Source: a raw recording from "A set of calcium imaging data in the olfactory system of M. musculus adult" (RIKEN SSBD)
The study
In vivo two-photon imaging of GCaMP (brighter when calcium rises; variant not recorded) at several stages of the adult mouse olfactory system, comparing activity during nasal airflow with activity during odors at several dilutions.

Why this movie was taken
It is one of many trials in a series pairing two odors (guaiacol, acetophenone) with periodic or continuous airflow. Here: guaiacol 1:1000, periodic airflow, one artificial sniff per 0.6 s (both inferred from file labels, the sniff period also from the series' signals). The tissue is olfactory bulb mitral/tufted cells, probably dendrites in glomeruli (inferred). Both panels show the same 509 x 24 µm strip. Top: fluorescence, gray, lightly smoothed. Bottom: dF/F against the mean of 47-52 s, blurred by 4 µm: black no change, red to yellow to white increases, blue to cyan decreases. 207 frames, 0.106 s apart, each the mean of 3 scans, cover 47.0-68.8 s of a 76 s recording. Stimulus times are not recorded; odor onset near 54 s is inferred from other trials as well as signal timing. No motion or bleaching correction, so drift can mimic change. The trial was not chosen for its content and may be uneventful.

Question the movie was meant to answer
Does fluorescence in the strip change over the recording, where and when, and is any change related to the sniff cycle or the presumed odor period?

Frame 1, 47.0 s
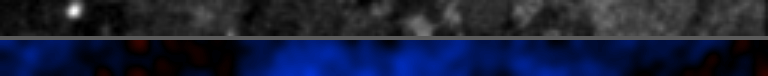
Mitral and tufted cells, the output neurons of the olfactory bulb, are the cells being imaged, probably through their dendritic tufts in the glomeruli. Each glomerulus collects axons from sensory neurons that share one odorant receptor, and those axons release glutamate onto the tufts. Periglomerular and short-axon cells adjust this input, so calcium in a tuft can rise or fall. In other work, many olfactory sensory neurons also respond to air pressure, so airflow alone can drive the bulb rhythmically. The trial asks how guaiacol, expected near 54 s, adds to or disrupts the rhythm set by an artificial sniff every 0.6 s.

Resting GCaMP fluorescence is uneven: mottled neuropil, brighter toward one end of the strip, probably spans several glomeruli, and one compact, very bright spot near the other end could be a cell body or a filled process. Calcium through the middle of the strip is now modestly below its own 47–52 s average, while a stretch beside the bright spot and the far end sit close to average. Because that average spans about eight sniffs, the dip is probably a trough between airflow-driven rises rather than inhibition. Slow drift could look the same, and one frame cannot separate them; a return within about 0.6 s would favour the sniff.

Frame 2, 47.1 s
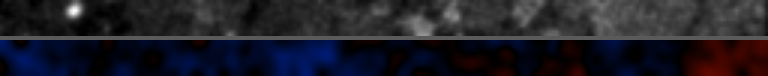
Calcium in the tufts through the middle of the strip has probably begun to climb out of its trough. Most of that stretch returns to near its 47–52 s average within about 0.1 s, and the bright patch at its edge gains raw fluorescence. The neuropil at the far end, opposite the compact bright spot, goes further and is now modestly above average. A change this fast argues against the slow drift raised earlier and fits sensory axons releasing glutamate during an airflow pulse, with calcium then entering the tufts.

The rise is not shared equally: part of the middle nearer the bright spot stays low, and the tissue beside the spot slips slightly below average. In other work, glomeruli differ in airflow sensitivity and sniff phase, which could explain this. A brief tissue movement or frame-to-frame noise could too, so the sniff reading needs a repeat about 0.6 s later.

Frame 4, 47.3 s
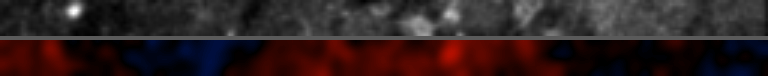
Calcium in the middle tufts has now risen past its 47–52 s average. Most of the gain came by 47.2 s and held at 47.3 s, which supports the rising phase of a sniff-driven response more than single-frame noise. The strongest rise is at a small bright patch within this stretch, where raw fluorescence also grows, perhaps a well-driven tuft or process. The tissue around and beyond the compact bright spot has also gone from low to modestly above average.

The regions are not in step. The far end, which rose first, has already fallen back to about average, while a stretch between the bright spot and the middle stays low. Different sniff phases among glomeruli could produce this, with later input or stronger local inhibition in the lagging stretch. However, the far end's fall within 0.1–0.2 s is fast for many GCaMPs, so noise or tissue movement may contribute there. Only a repeat in the same order would establish the phase differences.

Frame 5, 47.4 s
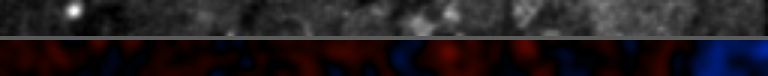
The middle tufts are probably past the peak of this calcium rise. Most of that stretch has slipped from clearly above its 47–52 s average to only slightly above it, and only small patches, including the bright one noted earlier, stay raised. With sensory input fading between airflow pulses, pumps and buffers would clear calcium from the tufts, perhaps helped by periglomerular inhibition. A trough at 47.0 s, a peak near 47.2–47.3 s and a decline now would fit a 0.6 s sniff, but this is not yet one full cycle.

The far end keeps falling and is now distinctly below average, so its drop is less likely to be single-frame noise. The stretch between the compact bright spot and the middle instead recovers to about average as the middle declines, as a later sniff phase would predict. Both changes are small, and a slight tissue shift could still mimic them.

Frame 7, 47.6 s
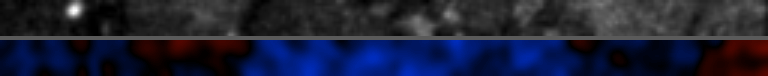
The middle tufts have fallen back into a trough. Their calcium drops below average by 47.5 s and deepens by 47.6 s, about 0.6 s after the first low. This completes one cycle at the expected sniff period and strengthens the airflow reading, though one cycle is not yet a rhythm. Sensory glutamate release has probably paused while the tufts clear calcium.

The stretch between the compact bright spot and the middle instead peaks near 47.5 s and is already weakening, supporting a later sniff phase there. The far end recovers to average, then rises above it, again leading the middle. The edges of both regions follow boundaries in resting fluorescence, so they are probably separate glomeruli with different timing. Opposite changes in neighbouring tissue argue against a uniform brightness artifact. However, the middle's main drop within 0.1 s is fast for many GCaMPs, so slight sniff-locked movement in depth could contribute.

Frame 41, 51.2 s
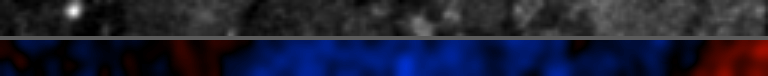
Airflow is still driving the tufts with an unchanged rhythm, about six sniffs after the last note. The middle tufts are back in a trough of similar depth at 51.2 s. In the latest cycle they rise from a low at 50.6 s to a peak near 50.9 s and are low again by 51.1 s. This recurrence makes airflow-locked input much more likely than noise or slow drift, with no lasting change before the expected odor. In companion trials with continuous airflow this rhythm is absent before the odor, so breathing or heartbeat does not set it.

The regional order also repeats: the far end leads, the middle follows about 0.2 s later, and the stretch toward the compact bright spot peaks last, near 51.0–51.1 s. The bright neuropil between the middle and far end has a weaker, less regular rhythm; it recovers late in this cycle, around 51.0 s, but its lag behind the middle stays under 0.1 s and is not constant, so a separate phase is uncertain. Differences in sensory input or local inhibition could set these phases. The bright spot shifts sideways by only about 0.1 µm with the sniff, and simple uniform movement poorly explains the staggered order, but movement in depth remains possible.

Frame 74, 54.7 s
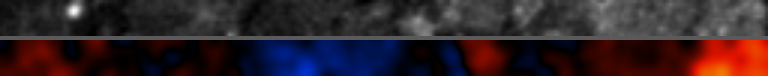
Guaiacol has probably reached the far-end tufts on this sniff. Their calcium jumps from below average at 54.6 s to well above at 54.7 s, exceeding the airflow rises seen so far. Raw fluorescence brightens too, with small bright points emerging. The jump stops at the border with the neighbouring bright neuropil, as expected if one glomerulus's receptor is strongly activated, and argues against a uniform shift or brightness change. It comes at this region's usual early phase, about 0.5 s after its weak rise at 54.2–54.3 s, so inhaled odor probably adds to the airflow input. With only one frame, persistence is untested.

The middle tufts still follow airflow: low at 54.2 s, high at 54.4–54.5 s, and low again in the part nearer the compact bright spot. A small patch on their far-end side instead turns upward at 54.7 s, perhaps another odor-driven site. The bright neuropil peaks around 54.5 s, with or just after the middle, and stays slightly raised.

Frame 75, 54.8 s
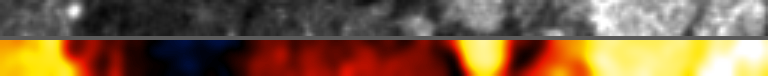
Guaiacol has now probably recruited several glomeruli on a single inhalation. The far-end tufts climb further, and within 0.1 s the bright neuropil beside them, the small patch near the middle and the tissue beyond the compact bright spot also far exceed their airflow rises. The earlier stop at the far-end border therefore reflected a difference in latency, not a response confined to one glomerulus. Receptors with higher affinity for guaiacol, or faster sensory input, could give the far end its lead. Strong glutamate release probably depolarizes the tufts enough to open voltage-gated calcium channels.

The bright neuropil surges when airflow alone usually left it low, so odor appears to override the airflow rhythm. The middle tufts rise only to about 17% above average, but that is slightly more than any airflow peak so far and falls where their trough was due, so the odor is probably driving them too. The stretch toward the bright spot stays near or slightly below average. Such sharply bounded differences, with raw fluorescence rising in the same places, argue against movement or a global brightness change. Persistence remains untested.

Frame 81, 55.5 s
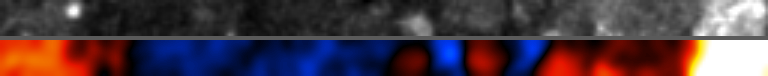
The guaiacol response now separates into sustained, pulsed and brief parts. The far-end tufts stay more than 100% above baseline throughout, dip at 55.3–55.4 s and climb again at 55.5 s. The bright neuropil beside them peaks at 54.9 s, then loses most of its gain by 55.4 s, while the small patch near the middle returns to about average. The patch and the tissue beyond the compact bright spot rebound at 55.5 s, about 0.7 s after the first surge, so another odor pulse has probably begun. The far end probably receives stronger or longer-lasting sensory input than the others.

The middle tufts join only briefly. They reach about 42% above average at 54.9 s, nearly four times their airflow peaks, then fall below average by 55.3–55.4 s. Guaiacol probably excites them weakly before inhibition or fading glutamate input cuts the response off. The stretch toward the bright spot largely misses its usual late rise and stays low, while narrow zones flanking the patch sink below their airflow troughs. Lateral inhibition from the driven glomeruli could explain this, but in other work suppressed mitral/tufted calcium was nearly always matched by reduced glutamate input (PMC8059884), and movement in depth remains possible.

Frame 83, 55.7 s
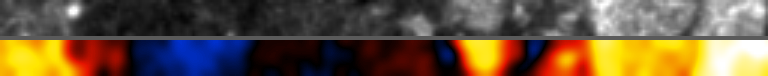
A second pulse of guaiacol is now driving the same strongly responding glomeruli. The bright neuropil jumps from only slightly raised to strongly raised by 55.6 s, then gains little more by 55.7 s. The small patch near the middle surges with it, and the tissue beyond the compact bright spot strengthens too. Renewed glutamate release onto these tufts probably outpaces calcium clearance. The far end again leads: it had climbed by 55.5 s and is now past its fastest rise, with parts slipping slightly, so its lead probably reflects consistently faster or stronger input.

This surge follows the first by about 0.7 s, slightly longer than the expected 0.6 s. In a companion trial with continuous airflow, guaiacol still drives the same glomeruli in pulses about 0.6 s apart, so odor delivery itself may be pulsed, and the timing need not come from the sniff alone.

The middle tufts recover only to about average and do not repeat their first surge, so guaiacol excited them strongly only at onset. The stretch toward the bright spot stays low, and the inner edges of the zones flanking the patch remain slightly depressed, consistent with lateral inhibition or weak input.

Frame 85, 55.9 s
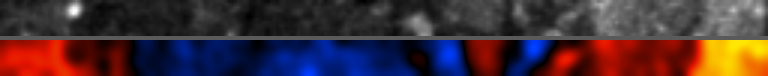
The driven glomeruli are now between guaiacol pulses, probably because sensory glutamate release has faded and the tufts are clearing calcium. Within about 0.2 s the bright neuropil, the small patch near the middle and the tissue beyond the compact bright spot all fall together from strongly to weakly or moderately raised, and raw fluorescence dims in the driven regions too. The far end, which had begun to slip before them, also declines but stays clearly the most active, supporting stronger or longer-lasting input there.

The middle tufts slip from about average into a trough, as deep as after earlier airflow rises. The stretch toward the bright spot stays below average and recovers only slightly at its usual late phase, so its airflow rhythm is weakened on a lowered baseline rather than gone. Because it does not fall with the rest, uniform dimming is unlikely, though movement in depth could exaggerate such a fast decay. The zones flanking the patch deepen as the patch fades, consistent with inhibition outlasting excitation, but the shared sniff trough could also contribute.

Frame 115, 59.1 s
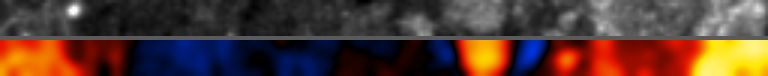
About 4.5 s after its apparent onset, guaiacol still drives the same glomeruli, but the far end has changed its mode. Its tufts have gone from a nearly continuous elevation to a deep pulse-by-pulse oscillation: they peak near 58.5 s, fall almost to average by 58.9 s and are strongly active again at 59.1 s. Their peaks have also shrunk, from about 150% above baseline or more to about 90%, while the patch and the tissue beyond the bright spot show no such decline and the bright neuropil holds steady after its larger first surge. Adapting sensory input or stronger periglomerular feedback at this glomerulus could do both; in other work, repeated inhalations make glutamate input adapt in some glomeruli and not in others (PMC8059884).

The far end leads and is already falling when the bright neuropil peaks near 58.6 s, which argues against uniform movement. A small round structure between the neuropil and the patch stays raised throughout while pulsing, perhaps a juxtaglomerular cell or a filled process.

The middle tufts have nearly lost their airflow rhythm and sit close to average, and the stretch toward the bright spot stays low all cycle. The same losses recur in companion guaiacol trials, so drift or bleaching is unlikely; lasting lateral inhibition or reduced glutamate input would fit.

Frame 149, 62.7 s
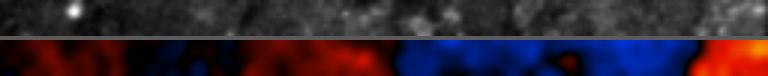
Guaiacol drive has ended, most likely because the odor was switched off. The bright neuropil, the patch and the tissue beyond the compact bright spot give a last near-full pulse near 60.5 s and are back to about average or below by 61.0 s. Such an abrupt stop argues against adaptation there. The far-end tufts alone keep pulsing, to about 30–40% above average near 60.9, 61.5, 62.0 and 62.7 s, and return to average between. These peaks exceed any airflow rise before the odor. They are missing in a companion trial with continuous airflow, so they need airflow pulses, perhaps acting on residual odor or a still excitable glomerulus.

The bright neuropil and the patch now remain mostly below average, perhaps from lingering inhibition or depressed sensory release. The small round structure fades to only slightly raised.

The middle tufts respond to odor offset instead: they climb to 22–24% above average at 61.1–61.7 s and are still raised at 62.7 s, while the tissue just beside them on the patch side sinks. This is probably a rebound from suppression, as seen in some odor-inhibited juxtaglomerular neurons (PMC3578271). It recurs in companion guaiacol trials, so drift is unlikely. The zones flanking the patch rise again near 62.2–62.3 s, and the stretch toward the bright spot regains its late rise, so their suppression was reversible.

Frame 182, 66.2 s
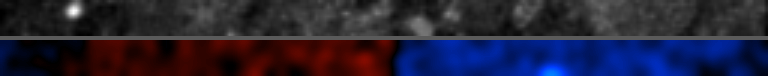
The far-end tufts have now lost their guaiacol drive and are back to a weak, airflow-sized pulse. Their pulses shrink from about 25% above average at 63.2–63.9 s to 10% at 64.5 s and just above average at 65.6–65.7 s. They then sit clearly below by 65.8–65.9 s and are only recovering at 66.2 s, so the larger pulses were probably residual odor or short-lived excitability. The lowered floor between pulses suggests an undershoot has begun.

The regional order of airflow alone has also returned. The far end leads, and the small patch and the zone between it and the middle peak near 65.8–65.9 s, with raw fluorescence brightening. The stretch toward the compact bright spot dips at 65.7–65.8 s and peaks last, near 66.1 s. This again fits reversible suppression of these areas during the odor.

Pre-odor baselines have not fully returned: the middle is still about 10% above average all cycle, though its offset rise has halved, while the bright neuropil stays about 10% below. A spot beside the formerly raised round structure stays lowest throughout. Lingering inhibition or depressed sensory release could hold the neuropil down. The same opposite offsets follow guaiacol in a repeat trial and the tissue has not visibly shifted sideways, so slow drift is a weaker explanation.

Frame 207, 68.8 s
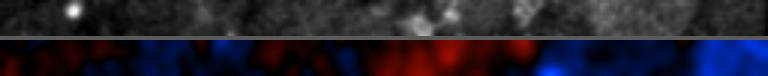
Airflow alone again sets the rhythm, but the far-end tufts, which guaiacol drove hardest, now sit in an undershoot. They stay 10–20% below their pre-odor average all cycle, lowest near 68.4–68.5 s and only partly recovering by 68.6–68.7 s. Depressed sensory release, lingering periglomerular inhibition or calcium-activated potassium current could hold them down. Other regions reach or exceed average, so uniform bleaching explains this poorly, and the same undershoot follows guaiacol in companion trials, which makes chance drift unlikely.

The patch and its surrounding zone are raised near 68.2–68.3 s, dip by 68.5–68.6 s and rise again by 68.8 s, most strongly on the middle's side, close to one sniff later. The stretch toward the compact bright spot still peaks later, near 68.5 s. These alternating phases show that airflow coupling survived the odor.

The middle's lasting elevation has mostly faded, which fits a slowly decaying rebound, and the bright neuropil has moved closer to average. The low spot beside the round structure has deepened to about 20% below average. It does so in a repeat trial too, so a chance movement is unlikely, but its cause is unresolved.

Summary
Mitral and tufted cells, probably imaged through their glomerular dendrites, receive glutamate from sensory axons, so each airflow pulse or odor inhalation can raise their calcium. From 47.0 to about 54.6 s, airflow alone drove weak cycles of 0.60 s. The far end led, the middle followed about 0.2 s later, and the stretch toward the compact bright spot peaked last. At 54.7–54.8 s, probably when guaiacol arrived, the far end, the bright neuropil, the small patch and the tissue beyond the bright spot surged far above this rhythm. The middle joined for one pulse (about 42%) and then lost most of its rhythm. Ten pulses followed about 0.6 s apart, the last near 60.5 s. Far-end peaks shrank during the odor; after the first surge, the other three held theirs. Meanwhile the stretch toward the bright spot stayed low and the zones flanking the patch dipped between pulses. When the drive stopped, by 61.0 s, the middle rebounded to about 24%. The far end kept moderate pulses until about 64 s and then fell into an undershoot, while airflow rhythms continued elsewhere.

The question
Fluorescence clearly changes, in both raw and dF/F signals. Before odor, the changes follow the sniff cycle: they recur every 0.60 s and are absent in companion trials with continuous airflow. Large increases begin at 54.7–54.8 s in bounded regions and stop near 61.0 s, matching the presumed odor period, and a repeat trial gives the same pattern. The odor pulses cannot be credited to sniffing alone, because they continue under continuous airflow, so odor delivery itself may be pulsed. Stimulus times are unrecorded, and the cellular cause is inferred. Sideways movement is very small, but small decreases could still include movement in depth.

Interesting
1. Glomeruli differ in timing. The far end leads during airflow and odor, and leads under continuous airflow too. Receptor affinity, input strength or local inhibition could set this. I am confident of the order, not of the cause. Faster imaging of sensory axons and tufts across several dilutions would test it.

2. The middle responds only to onset and offset. It surges once, flattens, then rebounds, and the same happens in two companion guaiacol trials, so drift is unlikely. In a companion trial, acetophenone (1:100) drives it strongly, so its receptors may simply prefer that odor. Some odor-inhibited juxtaglomerular neurons also rebound at offset (PMC3578271). My confidence in the pattern is high, in a suppression-and-rebound cause moderate. Imaging glutamate and calcium together would test it.

3. The stretch toward the bright spot, and the zones flanking the patch between pulses, are suppressed during odor and recover afterwards. Lateral inhibition would sharpen contrast between glomeruli, but other work found calcium suppression nearly always matched by reduced glutamate input (PMC8059884). My confidence in lateral inhibition is low. Locally blocking GABA receptors while imaging glutamate would separate these.

